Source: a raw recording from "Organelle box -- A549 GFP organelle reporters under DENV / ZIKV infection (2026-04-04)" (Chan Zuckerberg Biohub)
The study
Live human lung adenocarcinoma A549 cells, each well carrying one GFP-tagged organelle marker, were imaged every 6 h on a spinning-disk confocal, either uninfected or with Dengue or Zika virus. This marker has two wells per condition.

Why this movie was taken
It is one of 18 Zika fields (wells B3, B6) in a systematic collection, not picked for what it shows, so it may be uneventful. This field is from well B6. Left: GFP-tagged GOLGA2, a Golgi apparatus marker, as the archive's maximum projection, which may not span the cells' whole depth; it is reduced in size, with gamma 0.7 and fixed contrast, and the brightest parts can saturate. Right: label-free phase, one plane. 0.352 µm per pixel. Five frames, at 0, 6, 12, 18 and 24 h after the first; filming began a few hours after virus was added, exact delay and dose not given. No channel reports which cells are infected. Cells can move, divide or detach unseen between frames. Bleaching, drift and focus are uncorrected. Fields of one well may overlap and are not independent replicates.

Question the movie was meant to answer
Do the distribution and brightness of the Golgi marker, and the cells' shape and number, change over 24 h in the Zika-virus well, and how does this compare with uninfected and Dengue-virus wells?

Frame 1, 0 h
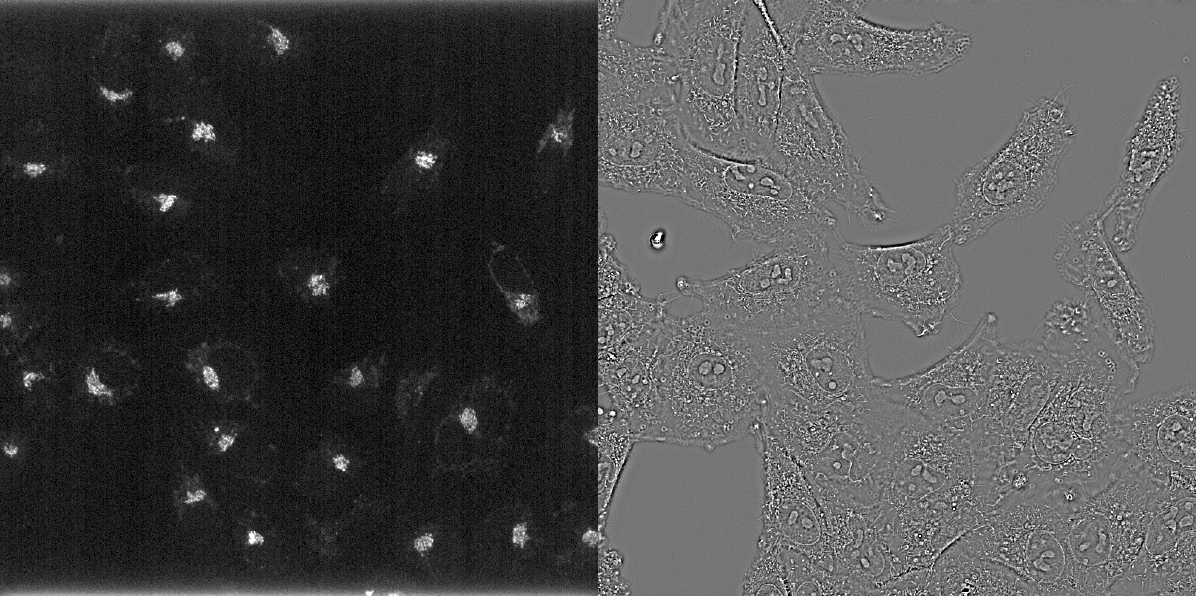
Most of these A549 cells still have the compact, juxtanuclear Golgi of a normally organised interphase cell, so any early infection has not visibly disturbed it across the field. GOLGA2 (GM130) is a matrix protein on the cis face of the Golgi, where it helps tether vesicles arriving from the ER and helps link stacks into a ribbon. Dynein and microtubules normally gather that ribbon near the centrosome. Here most labelled cells carry one dense, knotted cluster beside the nucleus, and the close-up resolves short tubular or plate-like elements within it. There are exceptions already: an elongated cell at the open edge has GOLGA2 spread through the cone of cytoplasm between its nucleus and its tip, and one cell within the sheet has only dim, loose elements. A few cells add a faint nuclear rim or perinuclear haze, perhaps tagged protein outside the Golgi or background, and one has a separate bright spot. Label intensity differs between cells, which probably reflects expression as well as Golgi shape.

In phase, the cells are flat and well spread, with clear nuclei and nucleoli; they form a patchy sheet, with elongated cells at its open edges.

From other work, Zika replicates on remodelled ER membranes, and its particles pass through the Golgi to mature, where furin cleaves prM. The experiment asks whether that burden disperses or dims the Golgi, or rounds and kills cells. Virus was added hours ago, so this is not a pre-infection baseline, and nothing identifies infected cells.

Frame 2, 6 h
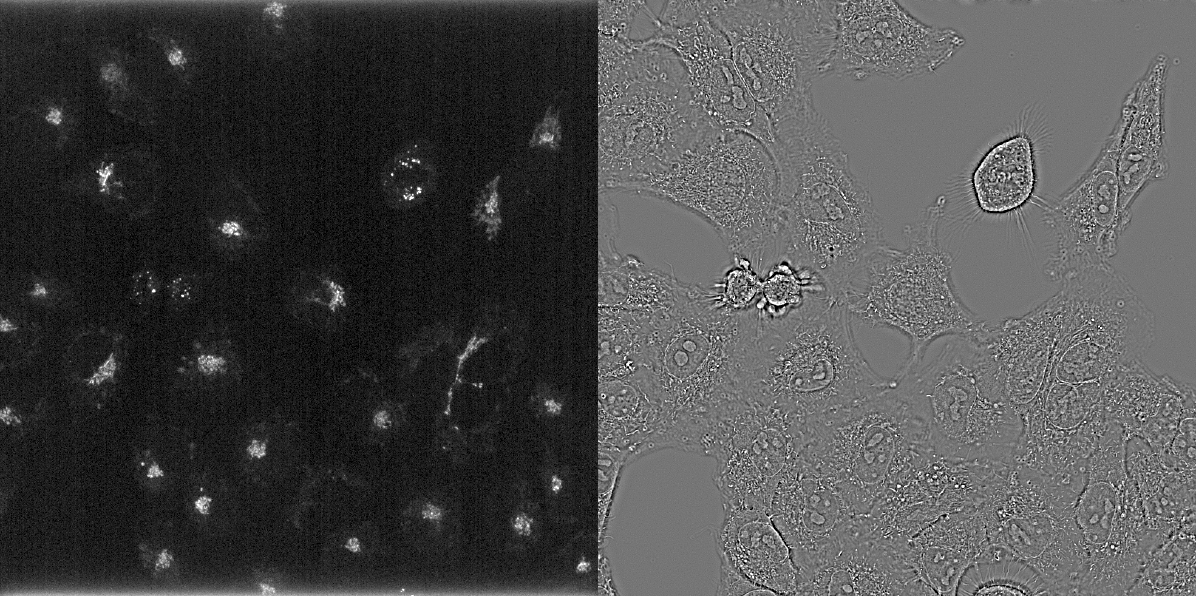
The clearest Golgi change is probably mitotic disassembly rather than viral damage. A cell at the sheet's open edge, probably the elongated one seen there earlier, has rounded up on radiating retraction fibres. Its GOLGA2 is now in bright puncta, gathered mainly in two groups at opposite sides, perhaps around the spindle poles. A pair of small, rounded, blebbing cells also carries scattered puncta in each partner, which fits daughters late in cytokinesis that have not yet rebuilt their ribbons; apoptosis could also give blebs and a fragmented Golgi. In other mammalian cells, mitotic CDK1 phosphorylates GM130 on serine 25, which favours importin-α binding; importin-α then keeps the tether p115 off GM130, so vesicles stop fusing back and the stacks vesiculate (PMC6754406). They reassemble after division.

One flat cell instead has a GOLGA2 ribbon drawn into a long, branched strand that follows the edge of a nucleus. In other human cells the ribbon extends along the nuclear envelope in S and G2 phase (PMC7290758), so approach to division is one explanation; reshaping by migration or a viral cause cannot be excluded. Most other cells keep compact juxtanuclear Golgi and stay spread, so no field-wide dispersal or cytopathic effect is evident.

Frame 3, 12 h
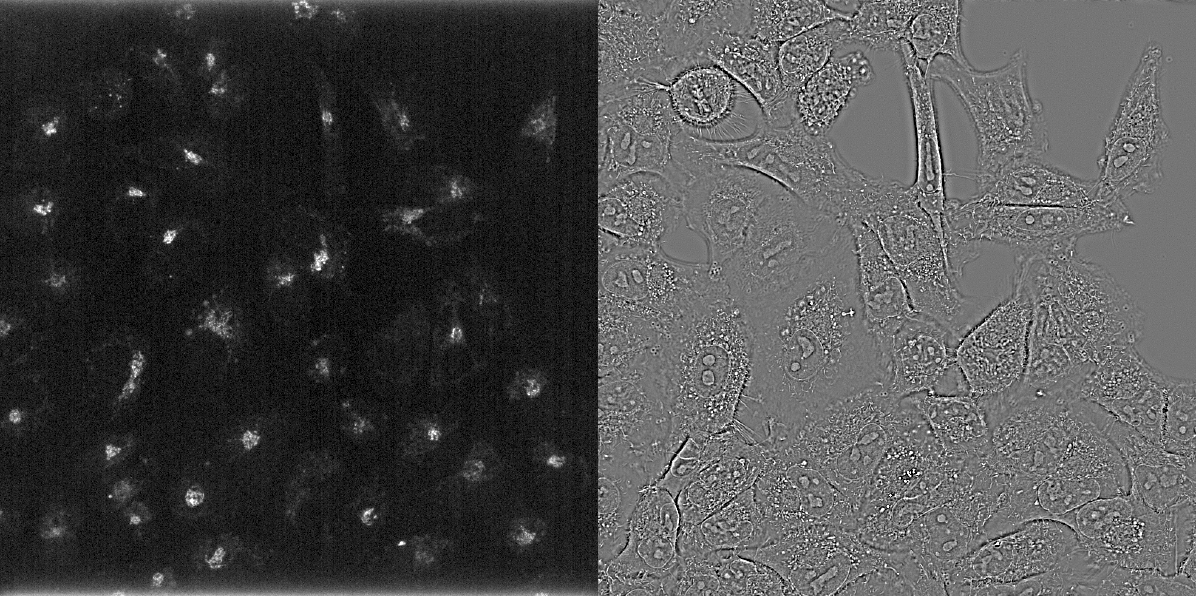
The cells that had dismantled their Golgi for division appear to have rebuilt it, which strengthens the mitotic reading of the 6 h puncta. The blebbing pair has given way to two spread cells with compact Golgi, favouring late cytokinesis over apoptosis. No rounded cell remains at the open edge; several flat cells with gathered GOLGA2 lie around its place, two of them pressed side by side. Some are probably its daughters, but a flat neighbour was already there at 6 h, and 6 h gaps prevent certain tracking. Another cell, in the upper part of the sheet, has rounded up with only dim, scattered GOLGA2 puncta and a bar-like body across its middle, probably aligned chromosomes at metaphase. Near it, a granular cell has drawn in its margins and put out small blebs while keeping a gathered Golgi, perhaps an early sign of injury.

More cells and Golgi clusters now occupy the field, and cells have partly closed the gaps, so division and migration continue. The long strand is gone; that cell may have regathered its ribbon or moved away. One large flat cell has a loose, spread Golgi with satellite spots among prominent rounded vesicles beside its nucleus. Infection, stress or simple spreading could explain this, but most Golgi remain gathered and no widespread cytopathic effect is visible.

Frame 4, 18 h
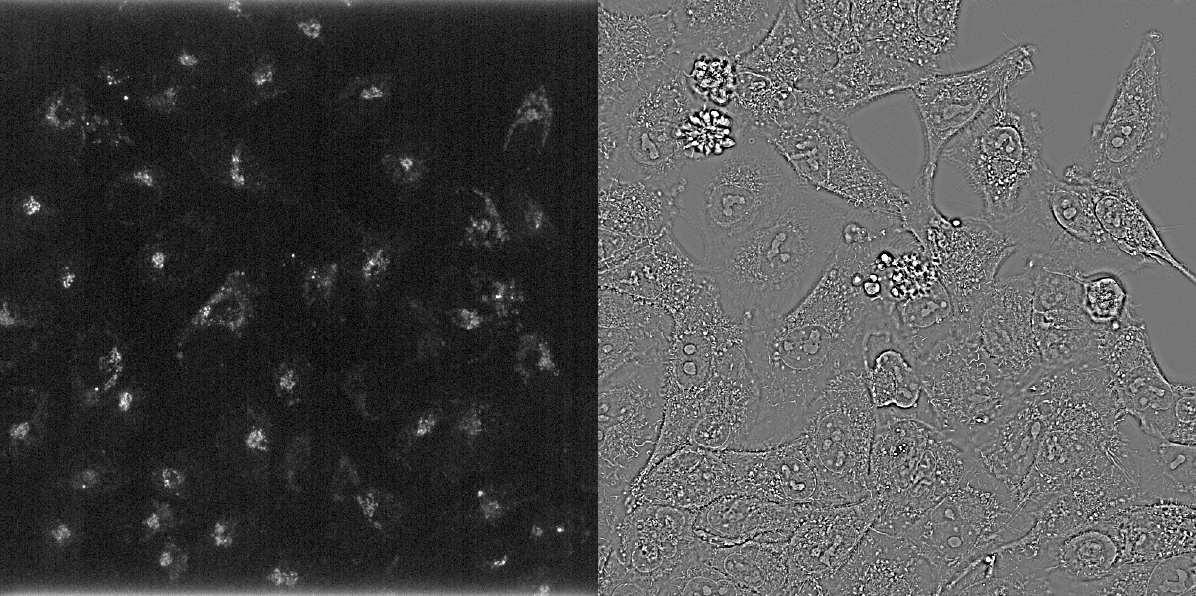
Some cells now appear to be dying, and the Golgi is loosening in many of the survivors. Two tightly blebbed bodies lie close to where the rounded cell stood at 12 h. They could be its daughters, or one could be the granular cell that was blebbing nearby; mitosis and cytokinesis are normally finished well within 6 h, so death or a failed division is more likely than late cytokinesis. A third heavily blebbed cluster has appeared mid-field, with only faint GOLGA2 and a few bright puncta, and a small rounded cell at the open edge carries scattered puncta, either mitotic or dying.

In several spread cells GOLGA2 is now in separate elements or strands. Some follow one side of a nucleus. In the cell that probably had the loose Golgi at 12 h, they instead enclose a finely granular patch of cytoplasm about 8 µm across, next to the nucleus rather than around it. In Zika-infected astrocytoma cells the ER condenses into a viroplasm beside the nucleus, and GM130-labelled Golgi spreads over its surface (PMC8699624). This patch resembles that arrangement, but no viral or ER marker identifies it; migration, post-mitotic reassembly and general stress could also loosen ribbons.

Many neighbours keep compact Golgi, so the response is uneven. The brightest clusters are dimmer, while GOLGA2 signal summed over the field is nearly the same as at 0 h, so redistribution and sharing among more cells explain more of this than outright loss, though bleaching may contribute.

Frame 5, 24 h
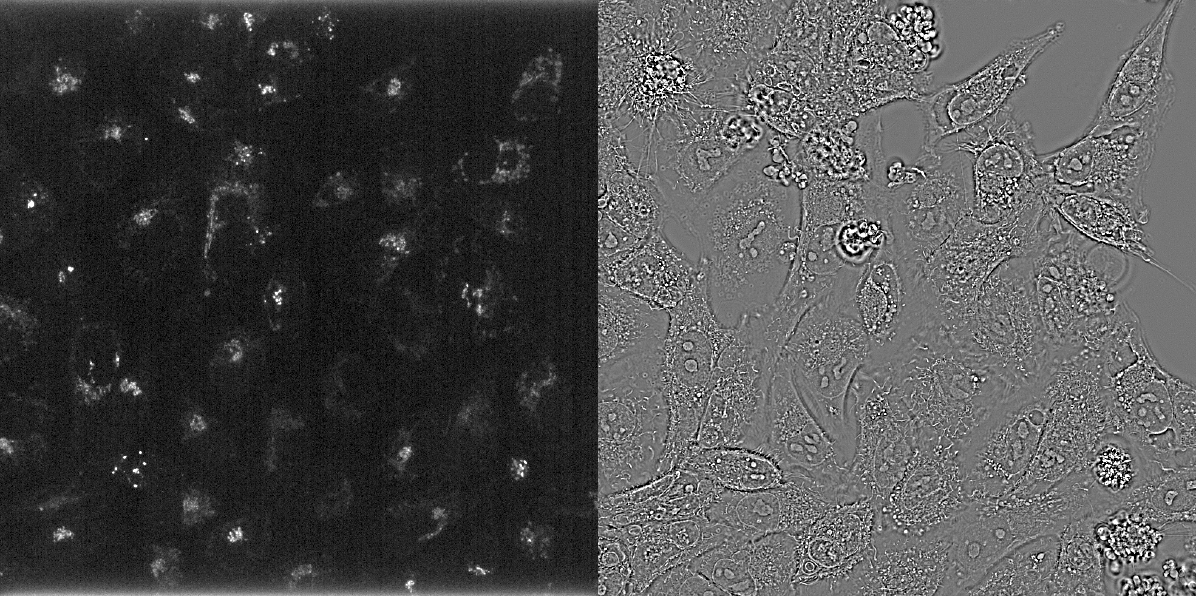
Cell death has probably spread, while most of the sheet survives and many cells keep a gathered Golgi. About ten blebbed or granular bodies now lie in the upper sheet, mid-field and lower right, against three or four at 18 h, though some may be remains of earlier ones. One granular cell is retracting on many long fibres with its GOLGA2 in a central clump. Several others also carry puncta or clumps, so Golgi material persists in them. Late mitosis might account for one or two, but not plausibly for so many; uninfected fields at the same hour hold only one or two such bodies.

Two narrowed, lens-shaped cells show a different Golgi change: GOLGA2 has condensed into bright, separate globules, bunched in one and scattered in the other. In other cells, caspase-2 cuts several golgins during pro-apoptotic stress (PMC4635215), so these could be cells beginning to die; entry into mitosis is also possible.

The strand-like Golgi persists in what is probably the same mid-field cell, now displaced, where it arches over a finely granular zone about 11 µm across beside the nucleus. Two edge cells now show a similar arrangement around zones about 6 to 8 µm wide, one with a GOLGA2 spot at its centre. Viroplasms assembled against the Golgi could look like this, but the zones are unlabelled. None of these cells has collapsed, so such rearrangement need not lead quickly to death. Zika is a plausible cause of both changes; which cells are infected remains unknown.

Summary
These A549 cells keep GOLGA2 (GM130) on the cis-Golgi, normally one ribbon gathered beside the nucleus. At 0 h most labelled cells had that compact form, with an edge cell already looser. At 6 h a rounded edge cell and a blebbing pair carried scattered puncta. By 12 h spread cells with clustered Golgi stood in or near their places, which fits mitotic disassembly and rebuilding. The sheet also became more crowded through division and migration.

From 12 h, and more clearly at 18 h, another pattern appeared: in some flat, interphase-looking cells GOLGA2 spread into separate elements or strands, and in a few these enclosed a finely granular zone beside the nucleus. Blebbed, probably dying bodies appeared at 18 h, and about ten were present at 24 h, when two narrowed cells held GOLGA2 in bright globules. Many neighbours kept gathered Golgi throughout.

From other work, dengue and Zika infections expand or disperse GM130-labelled Golgi (PMC8648732), and Zika builds a juxtanuclear viroplasm with Golgi on its surface (PMC8699624). The pattern here fits that, but this movie cannot show which cells were infected.

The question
Yes for this field, and the controls examined support a difference. Typically 75% of the GOLGA2 signal around a Golgi lay within 3.2 µm of its centre at 0 h, and 63 to 64% at 18 and 24 h. Two other Zika fields, one from each well, fell from about 85% to 59 and 67% at 18 h, with partial recovery at 24 h. Uninfected fields from both wells stayed compact (81 to 91% at 18 and 24 h). One Dengue field fell only slightly (83 to 76%) by 24 h, in keeping with reports that Dengue viroplasms mature more slowly (PMC8699624).

The brightest clusters dim in this field, but the summed GOLGA2 signal is about the same at 24 h as at 0 h while cells increase. One uninfected field's clusters also dim somewhat while its summed signal rises, so signal per cell probably falls here, but GOLGA2 loss is not established.

Cell shape diverges. About ten rounded, blebbed or granular bodies at 24 h compare with one or two in each uninfected field, about four or five in the Dengue field, and roughly six to ten in the other Zika fields. Cell cover rises from about 73 to 92%, but Golgi foci level off after 12 h, while both uninfected fields keep gaining them and almost fill. One field per well was compared, so this links the changes to the Zika wells without proving infection in any given cell.

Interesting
1. Golgi around a juxtanuclear zone. In a mid-field cell at 18 and 24 h, and in two edge cells at 24 h, GOLGA2 encloses a zone 6 to 11 µm wide beside, not around, the nucleus. It may be the Zika viroplasm. Similar rings appear in other Zika fields; in the uninfected fields, rings instead trace nuclei, notably in multinucleate cells. Moderate confidence in the form, low to moderate in its identity. Test: stain for dsRNA, envelope protein and an ER marker in the same cells.

2. Possible death after rounding. The rounded, probably metaphase cell at 12 h is replaced by two blebbed bodies at 18 h. This could be failed mitosis, death of both daughters, or death of one daughter and the granular cell nearby. Low confidence, since 6 h gaps hide the link. Test: image every 5–10 min with histone and caspase-3/7 reporters.

3. Narrowed cells with globular GOLGA2 at 24 h. Their Golgi may be breaking down before death, or before mitosis. Sure of the form, unsure of the cause. Test: follow them with caspase and phospho-histone H3 markers, with and without a caspase inhibitor.

